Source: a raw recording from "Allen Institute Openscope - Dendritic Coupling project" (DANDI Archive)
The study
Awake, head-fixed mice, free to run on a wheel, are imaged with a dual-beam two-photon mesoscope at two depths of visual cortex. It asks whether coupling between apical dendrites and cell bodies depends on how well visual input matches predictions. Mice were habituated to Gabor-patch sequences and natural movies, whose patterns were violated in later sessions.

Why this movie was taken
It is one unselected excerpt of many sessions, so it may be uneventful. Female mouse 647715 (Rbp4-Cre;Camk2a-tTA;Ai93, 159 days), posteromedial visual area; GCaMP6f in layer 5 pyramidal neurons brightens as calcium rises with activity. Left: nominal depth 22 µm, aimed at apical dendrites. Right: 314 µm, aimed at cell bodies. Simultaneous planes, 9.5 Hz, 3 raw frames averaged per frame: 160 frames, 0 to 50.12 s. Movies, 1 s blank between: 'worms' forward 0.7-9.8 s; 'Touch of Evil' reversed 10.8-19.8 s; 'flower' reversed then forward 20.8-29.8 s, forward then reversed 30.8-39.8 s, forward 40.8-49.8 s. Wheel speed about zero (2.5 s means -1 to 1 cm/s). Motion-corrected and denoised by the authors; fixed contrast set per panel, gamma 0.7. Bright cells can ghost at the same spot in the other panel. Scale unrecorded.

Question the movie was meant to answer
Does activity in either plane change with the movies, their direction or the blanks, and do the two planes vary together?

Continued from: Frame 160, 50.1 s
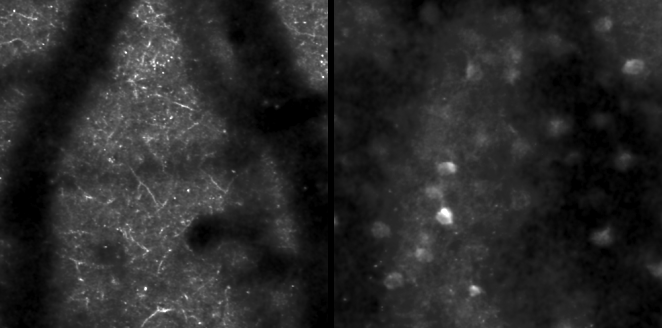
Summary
Layer 5 pyramidal neurons combine local and feedforward input near the soma with long-range feedback arriving at the layer 1 tuft. In other work, back-propagating spikes and dendritic calcium spikes link the two compartments. Here, in a mouse that was almost still, calcium rose in sparse, cell-specific bursts: somata jumped within a frame or two, then dimmed over about a second or more as calcium cleared. One central soma dominated from 2.2 to about 7 s. Later, small groups fired nearly together, at 18.3, 26.2, 38.5, 40.0, 44.8 and 47.9-48.2 s, but the whole population never did.

Many tuft segments recurred with particular somata far from their ghost positions. Four sites beside and above the rounded vessel lit with all eleven rises of the lower vessel-side soma, from 21.1 to 48.2 s, and at no other time as a set. The top cluster lit with the second central soma at 7.6 (weakly), 26.2, 34.7 and 39.7 s. The branched dendrite near the lower edge lit three times with a lower-edge soma (20.2, 23.6, 39.1 s), and an upper segment followed a blurred soma at 12.9, 30.3, 40.0 and 50.1 s. Other tuft events had no visible soma: segments at 9.8 s, a lower-edge group at 13.2, 17.0 and 19.9 s, and a second dendrite beside the rounded vessel (28.1, 35.6 s).

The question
Partly. Neither plane shows a shared change with any movie, direction or blank. Hints are limited to single cells. The lower vessel-side soma stayed dark through the first two movies and their blanks, then rose eleven times once flower clips began; flower came only in the later part, so elapsed time could explain this. Its rises repeated only partly between forward clips, and the one near 30.8 s began before onset. The third central soma (19.9, 40.0, 49.8 s) and one blurred soma (29.9, 40.0, 50.1 s) rose around or just after clip offsets. That is more than random timing of each cell would usually give (about 1.5% of simulations), but the test was chosen after seeing the data, and pooled over all cells the excess is not reliable.

The planes do vary together, cell by cell. For the lower vessel-side soma, larger rises came with larger tuft signals (correlation about 0.8). No branch was traced to a soma, so shared input remains possible.

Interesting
1. Coupling looks size-dependent. The second central soma lit its tuft cluster in four bursts but not in the smaller ones at 43.5 and 44.8 s, and the upper soma did so at 20.5 and 23.0 s but not in weaker bursts at 7.6, 8.8 and 25.2 s. In primary visual cortex about 40% of somatic transients faded before the tuft, most of them small, while only 1.4% of tuft events lacked a somatic one (PMC6974354). Confidence is moderate, because the display limit hides burst size. Electrically counted spikes in a traced cell would decide.

2. Tuft signals often fade first. The sites of the lower vessel-side soma halved in about 0.25-0.3 s, against 0.6-0.7 s for the soma, in the three rises measured. Slower somatic kinetics are known (PMC6974354). Two other pairings, the blurred soma and the lower-edge soma, showed little difference, so briefer dendritic events or continued somatic spiking may contribute. Matched bursts in traced cells would separate these.

3. Participation may be branch-selective. Four or more segments flared with a vessel-side soma at 28.7 s; in its weaker bursts only one returned at 31.8 s, and one fully plus one partly at 36.2 s. In other work branch-specific activity is rare and confined to the smallest events (PMC6974354). Calcium may invade only part of a tuft, or the others belong to different cells. Confidence is low; volumetric imaging of one traced tuft, with branch inhibition manipulated, would test it.

